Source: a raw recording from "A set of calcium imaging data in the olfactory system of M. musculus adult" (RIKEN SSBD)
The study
In vivo two-photon calcium imaging (Olympus FV1000) at several levels of the adult mouse olfactory system, comparing activity during nasal airflow and during odors at several dilutions.

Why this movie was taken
It is one trial of a concentration series that also has other butyric acid dilutions, 'Hex' trials and a no-odor blank. The mouse is living and tracheotomized, with artificial sniffing, one cycle per 0.6 s (inferred). GCaMP3 (brighter when calcium rises) reports mitral/tufted cells, inferred to be their dendrites in glomeruli. Odor: butyric acid 1:100 (read from the file label). Stimulus times are not recorded; onset at about 55 s is inferred from signal timing in sampled trials of the series. Both panels show the same 509 x 24 µm strip, about 0.66 µm per pixel. Top: fluorescence, lightly smoothed. Bottom: dF/F against the mean of 48-53 s, blurred 4 µm: black no change, red +30%, yellow +80%, white +150% or more, blue -25%, cyan -50%. 207 frames, 0.106 s apart, each the mean of 3 scans, covering 48.0-69.8 s of a 73 s recording. Motion, bleaching and detector offset are uncorrected.

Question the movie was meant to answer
Does fluorescence along the strip change during the trial, and if so where, when and in which direction?

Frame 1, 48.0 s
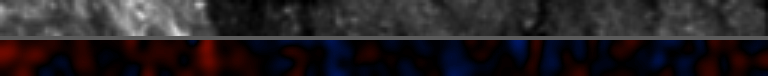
Mitral and tufted cells, the output neurons of the olfactory bulb, carry the GCaMP3 here, and the strip probably crosses their dendritic tufts in several glomeruli. From other work, each glomerulus collects axons from sensory neurons expressing one odorant receptor. Their glutamate excites the tufts, while periglomerular and short-axon cells restrain both the axon terminals and the tufts. Calcium enters the tufts through voltage-gated channels and NMDA receptors, so GCaMP3 reports local depolarization and spiking, smoothed over hundreds of milliseconds. Because of the tracheotomy, artificial sniffing sets nasal airflow independently of breathing, and airflow alone can drive some sensory neurons mechanically. The trial asks which glomeruli butyric acid at 1:100 excites or suppresses beyond that background; carboxylic acids often engage dorsal glomeruli.

The network now appears to be at rest or under ongoing airflow drive, about 7 s before the inferred odor onset. GCaMP3 is strongest in a textured stretch of about 140 µm, wide enough for one or two glomeruli, bordered by a dark zone that is perhaps a vessel or sparsely labelled tissue, with dimmer neuropil beyond. Resting brightness mixes expression, dendrite density and calcium, so it does not rank activity. The dF/F patches are weak and of both signs, slightly positive in the bright stretch, as expected from noise, small movements or spontaneous activity.

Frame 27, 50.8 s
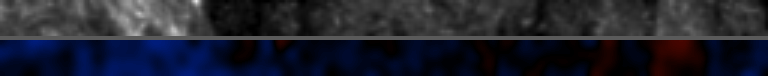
The mitral/tufted tufts are not silent before the inferred odor onset: they cycle with the artificial sniff, about once per 0.6 s, around a steady baseline. In the bright stretch's brightest part, the core, GCaMP3 swings by about ±13%, peaking at 48.7, 49.4, 49.9 and 50.5 s with lows between. The outer part swings less, by about ±8%, and roughly 0.1 s later, which hints at two glomerular territories. A narrow band about 35 µm wide near the opposite end runs nearly opposite to the core, by about ±5%, while the broad stretch between barely cycles.

Because the swings differ by territory in size and phase, pixel noise or a laser drift shared by the whole strip explains them poorly, so my earlier noise reading was too simple. Airflow-driven input, shaped by local inhibition, is plausible: in earlier work, patterned nasal airflow drove sensory axons in about half of glomeruli and mitral cell dendrites in more (PMC13116878). The tissue moves sideways by less than about 0.2 µm between phases, but small focus movement could still contribute. An odor response must outlast or exceed this cycling.

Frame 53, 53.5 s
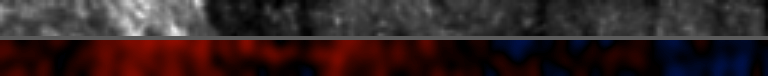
The mitral/tufted tufts keep cycling with each sniff, with no sustained response 1.5 s before the inferred odor onset. GCaMP3 in the bright core peaks near +10 to +13% at 51.1, 51.7, 52.3, 52.9 and 53.5 s, and falls to about -11 to -14% between. The narrow band near the opposite end peaks at about +5 to +7% in the core's low phases. The outer part again follows the core by about 0.1 s and swings less, which supports two glomerular territories.

The spacing is the 0.6 s sniff cycle, and its size and phase stay fixed within each territory. Airflow-driven input is therefore plausible, with the opposed band probably responding at another phase or being inhibited. Breathing or sniff-linked focus movement could mimic it, since even the weakly labelled dark zone brightens slightly with the core, although light from its bright neighbour may explain that. The latest rise, at 53.5 s, is one more sniff peak and not evidence of odor.

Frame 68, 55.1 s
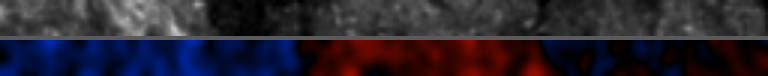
A middle territory of mitral/tufted tufts, about 150 µm wide, may be starting to respond as the inferred odor onset arrives. Its GCaMP3 signal is near baseline at 54.8-55.0 s and about 8-10% higher at 55.1 s, ending at the dark seams on both sides. On its side away from the bright stretch the rise already exceeds that tissue's earlier range of about ±4%. Such confinement fits one or two glomeruli receiving sensory input, probably butyric acid. However, it is one small sample, so it must persist or grow to count.

The bright stretch falls at the same moment, but its 0.6 s sniff cycle was due for a low at 55.0-55.1 s, so lateral inhibition need not be involved. The middle territory scarcely took part in that cycle before, which makes a sniff-linked movement a poor explanation for its rise.

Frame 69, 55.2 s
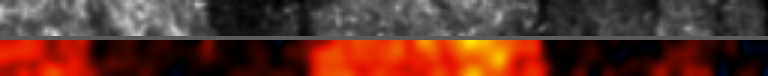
Mitral and tufted tufts in the middle territory are now responding, almost certainly to butyric acid. Their GCaMP3 signal climbs within one 0.1 s sample from about +10% to roughly +37% on the side near the bright stretch and +54% on the other, well beyond the earlier sniff cycling. The whole 150 µm rises nearly together and stops sharply at both dark seams, as expected if sensory axons release glutamate throughout one or two glomeruli during a sniff and the tufts fire a burst. The side away from the bright stretch is strongest, perhaps a second glomerulus or denser input.

The outer territory, about 60 µm wide, joins at around +27%, while the adjoining bright core is only slightly raised, at about +4%, which strengthens the case for two separate glomeruli there. Tissue movement explains this selective pattern poorly, and neither the middle nor the outer territory shows such a step in a no-odor blank. Odor timing is itself inferred from such signals, so persistence still matters.

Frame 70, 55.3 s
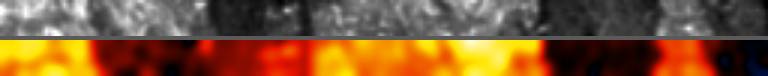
Mitral and tufted tufts in several glomeruli are now being driven together, almost certainly by butyric acid. GCaMP3 in the middle territory climbs further, to roughly +60% on its near side and +90% on its far side. The outer territory jumps from about +27% to +72%, nearly catching up after starting about 0.1 s later. From other work, glomeruli join a sniff in sequence, the most sensitive receptors first (PMC12236928), so the outer glomerulus may get weaker or later input. Calcium entry and GCaMP3's slow binding also stretch the rise.

The bright core stays near +10% beside its sharply rising neighbour, so it is probably a separate glomerulus whose receptor binds this odor poorly, or one held down by local inhibition. The narrow band near the opposite end joins at about +40%, so its earlier opposite swings did not predict inhibition by odor. The dark zone also rises, most beside the middle territory, reaching about +33%; it may contain sparse tufts, or out-of-focus light may be adding to its low baseline. Between the middle territory and the narrow band, about 70 µm of tissue stays near +3%, so the drive skips whole territories.

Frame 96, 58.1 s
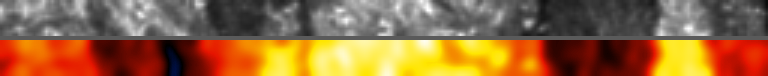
Mitral and tufted tufts sustain the butyric acid response for nearly 3 s, and successive sniffs renew it: the outer glomerulus's GCaMP3 swings between about +98% and +36% every 0.6 s. The middle territory's far side peaks near +138% at 55.7 s, then sags to about +75%, while its near side stays near +107%. This supports two glomeruli, one adapting faster through receptor fatigue or presynaptic inhibition. In another trial an odor labelled 'Hex' excited the far side with little response on the near side, which fits.

Other tufts are recruited late. The far end, flat at 55.3 s, reaches about +60% by 56.4-56.7 s and falls to +30%; the narrow band holds near +85%. A strip in the dark zone peaks near +122% at 57.1 s, after its neighbour, so it probably has active dendrites of its own as well as any stray light.

The bright core rises to about +34% at 55.6 s, then sinks until its inner part dips near -10% once per sniff from 57.2 s. A no-odor blank shows a core rise from about the same time, so odor may not cause it; the dips could be lateral inhibition or movement.

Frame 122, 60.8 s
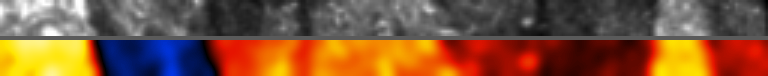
Mitral and tufted tufts are diverging about 5 s into the butyric acid response: the middle territory winds down, while the outer glomerulus stays strongly driven by each sniff. GCaMP3 in the middle territory falls from about +107% to +57% on its near side and from +75% to +24% on its far side. The dark-zone strip also fades, while the narrow band holds near +75%. Such unequal decay fits sensory adaptation specific to each glomerulus, for which there is peripheral evidence (PMC4585128), or presynaptic inhibition, better than bleaching or simple odor removal.

The core dips once per sniff, to about -9 to -12% and to about -17% in its inner part at 60.8 s, returning to slightly above baseline between. The outer tufts peak near +78 to +90% at those lows. Before odor they peaked about 0.1 s after the core, so odor has shifted their sniff phase, which a fixed focus movement would explain poorly. The core's cycle is no larger than before odor, so the alternation alone does not show inhibition. Its average has sunk to slightly below baseline; mild lateral inhibition is possible there, as is loss of excitatory drive.

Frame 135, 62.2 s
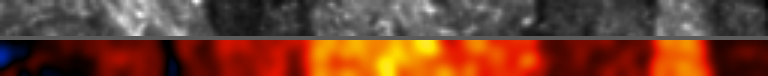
Mitral and tufted tufts in the outer glomerulus abruptly lose their drive, probably because the odor ends at about 61.5 s, while the middle territory stays active. GCaMP3 in the outer tufts dips to +44% at 61.1 s and rises to a last, smaller sniff peak of +71% at 61.4 s. The next peak, due at about 62.0 s, never comes, and the signal decays to around baseline by 62.2 s. The far end falls at the same time, from about +23% to +8%. Outer tufts switch off at nearly the same moment at two weaker butyric acid dilutions, which fits a shared stimulus end better than adaptation or a failed sniff.

The middle territory's near side holds at about +50-73% and its far side recovers slightly, to +35-41%, while the narrow band sinks to cycle between about +38% and +64%. Odor still clinging to the nasal lining, or receptors that release it slowly, could keep these glomeruli driven.

The core rises as the outer tufts fall, its sniff peaks growing from about +5% to +15%. That fits release from odor-evoked inhibition, though movement remains possible and the narrow inner part gains less.

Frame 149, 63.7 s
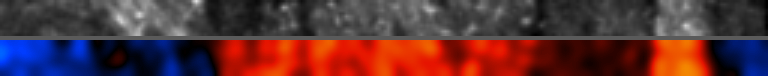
Mitral and tufted tufts in the outer glomerulus have gone from strong excitation to suppression below their pre-odor level. Their GCaMP3 signal reaches about -14% by 62.7 s and -18% by 63.7 s, ending sharply at the core's border. The sniff cycling they showed at rest has nearly vanished too, so the tufts have probably lost the ongoing airflow drive they had before odor, through sensory adaptation, lingering periglomerular inhibition or hyperpolarization after firing. In earlier work, suppressed mitral/tufted calcium signals usually came with reduced glutamate input (PMC8059884), which favours loss of drive. The far end also slips from about +8% to -7%. Bleaching explains this poorly, since a no-odor blank stays near baseline here; a lasting focus shift is harder to exclude.

The middle territory cools to about +34% on its near side and +25% on its far side, while the narrow band cycles between about +37% and +63%, so some glomeruli remain driven.

The core is high at 62.9 and 63.4 s and low at 63.2 and 63.8 s, with the narrow band roughly opposite. That continues the 0.6 s sniff cycle, on an average falling back toward baseline.

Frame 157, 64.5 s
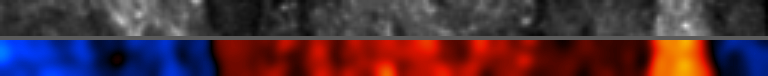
Mitral and tufted tufts continue the slow wind-down of the butyric acid response, with a sniff-rate modulation on top. GCaMP3 in the middle territory slips from about +34% to +22% on its near side and to about +19% on its far side, and the dark-zone strip fades from roughly +34% to +14%. The narrow band still cycles between about +37% and +60%, so its input is adapting least or its receptor is still holding odor. The outer tufts stay at about -20% with almost no sniff cycling, and the far end remains low, at about -9%. Nearly 2 s of this fits loss of resting drive or lasting inhibition.

The core is low at 63.8 s, near baseline at 64.1 s and low again at 64.4 s, at about -13%. That continues the 0.6 s cycle, with the near side of the middle territory following and the narrow band opposite. Alternating glomerular drive is likely, because the pattern matches that before odor and the tissue hardly shifts sideways between phases, but small focus movement is not excluded. The core's average between swings, about -7%, hints at mild inhibition or lost drive.

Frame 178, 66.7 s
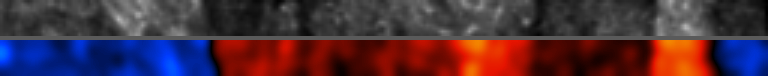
Mitral and tufted tufts hold a late, unequal pattern about 11 s after the inferred onset, but one glomerulus is becoming active again. The middle territory's far side now brightens once per sniff, its GCaMP3 peaks growing from about +22% at 64.9 s to +30%, +34% and +37% at 65.5, 66.1 and 66.7 s, with lows near +16-20%. Its near side meanwhile fades from about +22% to +13%, so the two sides part again. Recovery from adaptation while some odor remains, or release from inhibition, could revive the far side's drive.

The narrow band weakens, its sniff peaks slipping from about +56% to +48%, so its input is probably adapting too, or the odor is thinning. The outer tufts remain at about -15 to -23%, with a faint sniff cycle returning in step with the far side, and the far end stays near -13%.

The core swings between about -4% and -17%, its inner part lowest. A no-odor blank stays close to its baseline at this time, so bleaching is unlikely; loss of resting drive or mild inhibition fits. The same dendritic structures are visible at both phases, so the swings need not come from focus movement.

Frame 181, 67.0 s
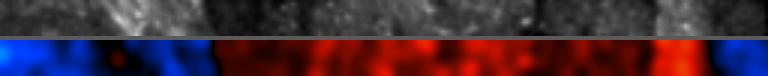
Mitral and tufted tufts pass through another half of the sniff cycle, with no new odor event. GCaMP3 in the part of the core next to the outer tufts climbs from about -13% at 66.7 s to near baseline by 67.0 s, while the narrow band slips from roughly +43-47% to +30%. This opposition over 0.3 s repeats the earlier swings, which had the same phase before odor, so alternating airflow drive is plausible and focus movement remains a possible contributor.

The middle territory's far side falls from about +37% to +21%, as it does after each sniff peak, so the fall does not end its revival. Its near side edges up with the core, so by 67.0 s the territory is more even, at about +17-21%, while the dark-zone strip dims to around +7%.

The core's inner part, the outer tufts and the far end stay at about -14 to -20%, showing that the slow suppression outlasts individual cycles. Mild inhibition or lost resting drive fits; bleaching fits poorly, since the blank shows no comparable loss, but slow focus drift remains unexcluded.

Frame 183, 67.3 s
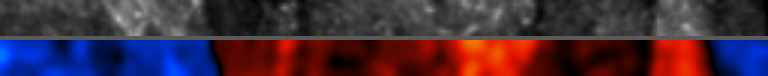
Mitral and tufted tufts on the middle territory's far side brighten again, about 0.6 s after their peak at 66.7 s, as the next sniff drives them. Their GCaMP3 signal climbs from roughly +21% to +36% over about 0.2 s, stopping at the dark seam, while the near side slips from about +17% to +10%. Residual butyric acid or airflow drive to a separate far-side glomerulus probably does this. The dendrites there brighten without shifting sideways by more than about 0.3 µm. Focus movement may add to the rise, but this tissue scarcely cycled before odor, so movement alone explains it poorly.

The core loses its brief return toward baseline, falling to about -15%, as expected for the opposite half-cycle. The narrow band reaches its low of about +18% at 67.2 s and recovers to +27%, lower than its previous lows, continuing its slow fade. The outer tufts and far end stay suppressed, at about -18% and -15%, so the slow pattern is unchanged beneath the cycling.

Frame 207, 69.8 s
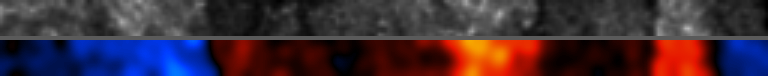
Mitral and tufted tufts in the outer glomerulus are probably escaping suppression about 15 s after the inferred onset. At successive sniff peaks their GCaMP3 signal rises from about -17% (67.4 s) to -14% (68.6 s), -13% (69.1 s) and -7% (69.8 s), and the lows between rise too, from about -22% to -18%. Bleaching would not reverse. Waning inhibition or returning airflow drive fits, and a weak sniff cycle has returned with it.

The middle territory's far side strengthens at those same phases, its peaks growing from about +36% to +51% with lows of only +20-25%. Tufts that hardly cycled before odor are now strongly sniff-modulated. Recovery from adaptation with residual odor, or airflow drive released from inhibition, could do this. The far side also revived at two weaker dilutions, so a chance focus shift in this trial is an unlikely cause. The near side and the dark-zone strip approach baseline as their drive fades.

The narrow band keeps fading slowly, its sniff peaks falling from about +38% to +33% and its lows from +18% to +13%. The core and far end stay low, at about -17% and -13%, so recovery is not general.

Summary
Sensory axons converge on glomeruli by receptor type and excite mitral/tufted tufts, while local interneurons restrain both. GCaMP3 reports the resulting calcium, probably from depolarization and spiking. From 48 to 55 s the core and outer tufts cycled with the 0.6 s sniff, by about ±13% and ±8%, the narrow band nearly opposite; the middle territory barely cycled. The middle territory began to rise at 55.1 s and the outer glomerulus at 55.2 s, almost certainly driven by butyric acid. The middle's far side peaked near +138% at 55.7 s. The narrow band joined by 55.3 s, and the far end and dark-zone strip peaked later, at 56.4-57.1 s.

Responses then diverged. The outer tufts swung with every sniff, between about +40% and +90%, until the odor probably ended near 61.5 s; they fell to baseline by 62.2 s and to about -20% by 64 s, partly recovering by 69.8 s. The middle faded, its far side first, but from 65 s that side revived with each sniff, reaching +51%. The narrow band declined slowly. Unequal input, adaptation and inhibition probably shaped these courses.

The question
Yes, fluorescence changes along the strip, in both directions. Increases are answered clearly: 55.2 s shows the confined onset in the middle and outer territories, 60.8 s shows lasting, uneven excitation, and 66.7-69.8 s shows residual signal in the middle's far side and narrow band. In the series' no-odor blank, the middle, outer and narrow-band territories stay near baseline, so their increases are very probably due to odor. The core's early rise is not secure, because the core also rises by about 13-22% in the blank from 55.6 to 61 s, perhaps through a change of airflow or valve.

Decreases are answered partly. The late lows of the outer tufts, core and far end are not bleaching, since the blank shows no comparable loss, and they recur at 1:300; slow focus drift is less certain. The core's sniff-by-sniff dips were present before odor, so only its lowered average counts, and that is small until late. The stimulus time is inferred from such signals, and uncorrected offset makes dF/F sizes uncertain, especially in dark tissue.

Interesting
First, the outer glomerulus drops from about +90% at 60.8 s to below baseline by 62.3 s and loses its resting sniff cycle, while neighbours stay excited. The same drop occurs at two weaker dilutions, so odor end is its probable cause; the undershoot suggests lost airflow drive or lasting inhibition. Earlier work found suppressed mitral/tufted signals usually accompanied by reduced glutamate input (PMC8059884). Logging the odor valve and imaging sensory axon terminals would separate these.

Second, odor moves the outer tufts' sniff peak from about 0.1 s after the core's to nearly opposite it, as it also does at both weaker dilutions but not in the blank. This suggests that odor changes when in the sniff a glomerulus is driven. Small focus movement is not excluded, but sideways shifts between phases are at most about 0.3 µm. Changing or stopping artificial sniffing, with a calcium-insensitive marker imaged in several planes, would test it.

Third, the middle's far side responds first and strongly, adapts within seconds, and revives with growing sniff peaks after 65 s, as it also does at the weaker dilutions. Residual odor combined with recovery from adaptation, or rebound from inhibition, could cause this. Longer recordings, flushing the nose with clean air, and blocking GABA receptors locally would distinguish them.

